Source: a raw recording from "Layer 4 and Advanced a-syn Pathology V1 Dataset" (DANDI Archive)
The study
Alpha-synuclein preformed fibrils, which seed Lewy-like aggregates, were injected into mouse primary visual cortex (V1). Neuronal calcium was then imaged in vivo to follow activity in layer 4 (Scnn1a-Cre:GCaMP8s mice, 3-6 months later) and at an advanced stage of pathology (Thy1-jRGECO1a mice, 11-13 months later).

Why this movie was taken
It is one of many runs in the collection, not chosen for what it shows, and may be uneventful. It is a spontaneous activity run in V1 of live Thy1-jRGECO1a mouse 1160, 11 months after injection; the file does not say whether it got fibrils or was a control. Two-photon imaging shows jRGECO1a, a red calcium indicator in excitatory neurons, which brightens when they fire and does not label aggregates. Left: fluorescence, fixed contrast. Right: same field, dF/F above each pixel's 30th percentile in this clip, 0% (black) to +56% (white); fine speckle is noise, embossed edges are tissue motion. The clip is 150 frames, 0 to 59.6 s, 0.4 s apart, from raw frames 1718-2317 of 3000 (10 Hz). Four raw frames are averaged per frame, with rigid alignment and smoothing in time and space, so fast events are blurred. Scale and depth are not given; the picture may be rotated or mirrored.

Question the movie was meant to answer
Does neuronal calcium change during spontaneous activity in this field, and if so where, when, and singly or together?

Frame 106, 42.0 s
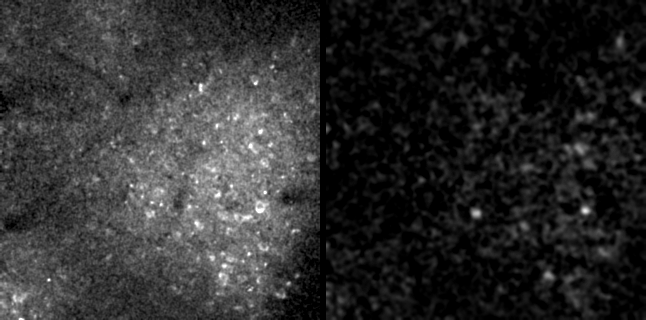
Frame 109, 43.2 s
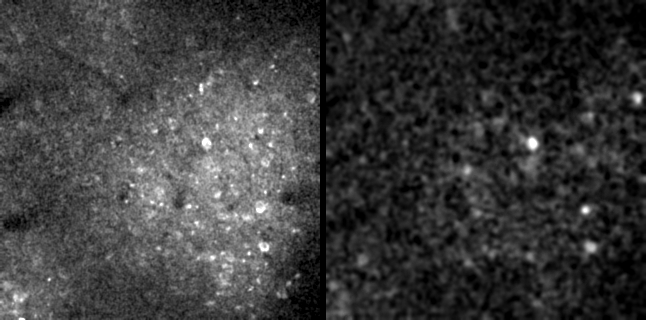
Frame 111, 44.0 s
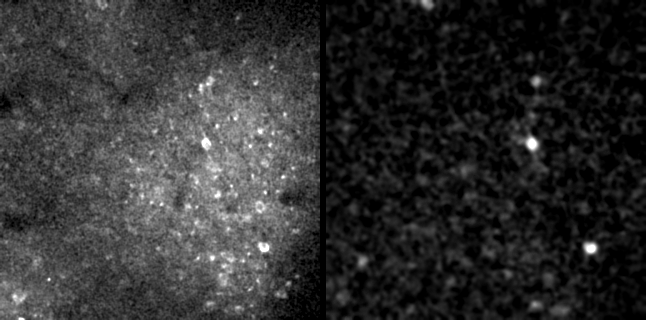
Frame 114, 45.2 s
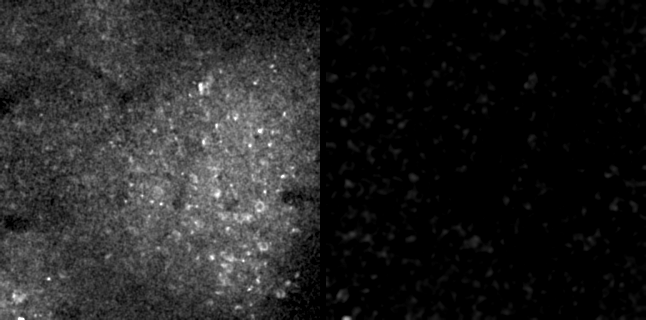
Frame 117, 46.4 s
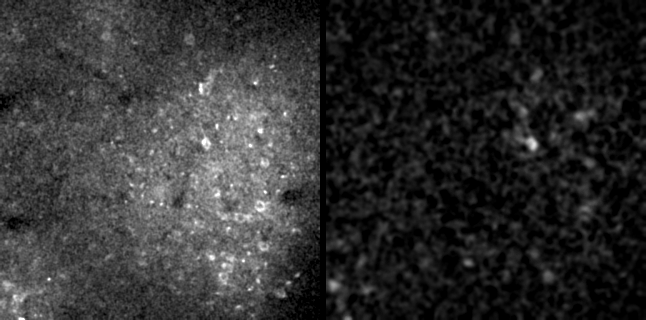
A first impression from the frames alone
The same three separated neurons appear in two consecutive shared rises, apparently with the upper-central cell leading. Seen: the upper-central soma, the lower ring and the left soma are all raised at 43.2 s. After near silence at 45.2-45.6 s, dF/F returns at the same three places by 46.4-47.6 s. In the notes the upper-central cell rises first both times (strong at 42.8 s, then 46.4 s). The lower ring follows at 43.2 s, and a lower soma, probably the same ring, joins at 47.2 s. Inference: this could be brief re-expression of one ensemble with a preserved order across an intervening silence, not independent recruitment. Two repeats are few, and the upper-central cell also fires at 24.0-24.8 s without the lower ring being evident.

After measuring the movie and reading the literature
Three cells flare twice, but no proven group
In one minute of resting activity in a mouse's visual cortex, three separated cells really did brighten together twice, 3.6 seconds apart, but once the many possible pairs of events are allowed for, this is no more than a busy field would be expected to show, and their order does not hold at other times.

The question is whether a few excitatory neurons in mouse visual cortex fired as a group, fell silent, and fired again in the same order. The test that matters came out against it: allowing for the choice among 14 adjacent event pairs, an overlap this large arises by chance with p 0.088 in this clip and 0.31 over five movies. The other needed test, 10 Hz traces from all 3000 frames, cannot be run here.

What is seen is sound. In 2 of 2 events, 3 of 3 named cells rise, return to near baseline at 45.6 s and rise again near 47 s. Neuropil was subtracted, shifts are small, and the indicator decays in 110-180 ms in its line paper, so the second rise is new firing.

The description needs correcting. Nine cells are shared, out of 29 in the first event and 22 in the second, so 20 of 29 did not return. The gap-side cell starts before the upper cell in both events. The upper cell and the ring also rise together at 24 s without the left cell.

Membership: the triple coincides twice against about 0.8 expected, p 0.17-0.19. The wider set shares 9 cells against 4.3, p 0.01 before correction, and p is 0.03 or less in 22 of 24 settings, but an amplitude test is mixed, p 0.0015 to 0.68. The nine cells are not specially active together in the other 13 events, save one at p 0.026 uncorrected. A planted group was detected. Pairs of events with real excess overlap do occur in 3 of 5 movies, but the focal pair is not the best in its clip.

Order: upper before ring in 3 of 4 shared rises, upper before left in 2 of 3. Onset-rank correlation is 0.60, p 0.056 in the main setting, 0.48-0.87 at higher thresholds and 0.12-0.31 at the loosest. Smoothing alone did not produce a 0.45 s lag in 3000 simulations, yet lags are about one frame. The clip is 600 of 3000 raw frames, so excerpting leaves only two events.

I favour selection from a busy, jointly driven field (inference, about 50%), then partial re-recruitment (about 42%). The drive is untested. Recurring ensembles in resting V1 are established (PMC8376248); nothing new is demonstrated beyond it. The record does not analyse this, no source paper was found, and the injection group is unknown, so no link to pathology is made.

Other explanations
(a) Partial, brief re-recruitment of an overlapping group: about 42%. For: uncorrected overlap above; co-recruitment beyond chance does exist in 3 of 5 movies (best pair z 5.0, 4.4, 4.0; p 0.004 or less), though in this clip the best pair is not the focal one. Against: corrected p 0.088-0.46; amplitude-rise test p 0.68, 0.08, 0.0015, 0.054; first loose list z 1.8.
(b) One ensemble with preserved order: about 5%. For: onset-rank rho 0.48-0.87 at thresholds 0.12-0.2 (p 0.05 or less in 14 of those 18 settings); B minus A near 0.5 s in 3 of 4. Against: 0.12-0.31 in all 6 loosest settings; 0.60, p 0.056 in the main setting; without the early cells 0.10 to 0.75, and -0.35 to -0.24 in the loosest; 5 of 45 adjacent pairs reach p 0.05, and the focal pair is not one; A-B reverses at 24 s and A-C at 8 s.
(c) Motion, focus or laser: below 2%.
(d) Indicator carry-over: below 1%; traces return to baseline and Thy1-jRGECO1a half-decay is 110-180 ms.
(e) Fibril effect: cannot be tested, group not stated.

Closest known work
Nearest: PMC8376248 (Perez-Ortega 2021; passages read): recurring spontaneous and evoked ensembles in mouse V1 layer 2/3, tested against circular-shift surrogates. Same: groups of V1 cells co-active again in rest. Differs: GCaMP6, many events, weeks; no two-event lag order in the passages read. Left as new after this paper: nothing demonstrated; only an untested hint of order.
PMC3689151 (passages read): CA3 slice sequences above a surrogate that keeps cell counts and population timing; says significance is disputed. Differs: hippocampus, 2 ms against 400 ms.
PMC8643497 (passages read): striatal PFFs, S1, 9 months; more activity and whisking-linked correlation, no difference when stationary. No recurring ordered sets in the passages read.
PMC6181368 (passages read): Thy1-jRGECO1a kinetics.
PMC1765463 (Luczak 2007, cited; could not be opened): a lead on preserved order, not read. PMC4183303: also could not be opened.

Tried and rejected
Motion, focus and light: rejected. Indicator carry-over: rejected. Averaging: simulated cells with one true onset and varied spike trains, 4-frame averaged and 1-2-1 smoothed, gave lag SD 0.14 s and 0 of 3000 at 0.45 s or more, so smoothing alone does not make the B minus A lag but does swamp the 0.07 s A-C lag. Noise-resampled B minus A SD 0.05-0.10 s. Positive control: planting 4, 8 or 12 shared cells raised z to 3.4, 4.6, 5.0, so the test detects a group. Adjacency effect: mean z 0.54, 0.45, -0.24, -0.32, -0.15 over five movies, no general rule. Same-mouse matching failed with the control passing. Not run: 10 Hz traces from all 3000 frames, because the raw data are not supplied.
Corrections to my first version: 'partly supported' and 65% for re-recruitment are withdrawn after the multiplicity test; the A-C reversal at 8 s had been left out; 'sometimes below zero' applies only to the loosest threshold; dark corners vary by 3.4%, not 2-3%; the cross-movie counts were garbled.

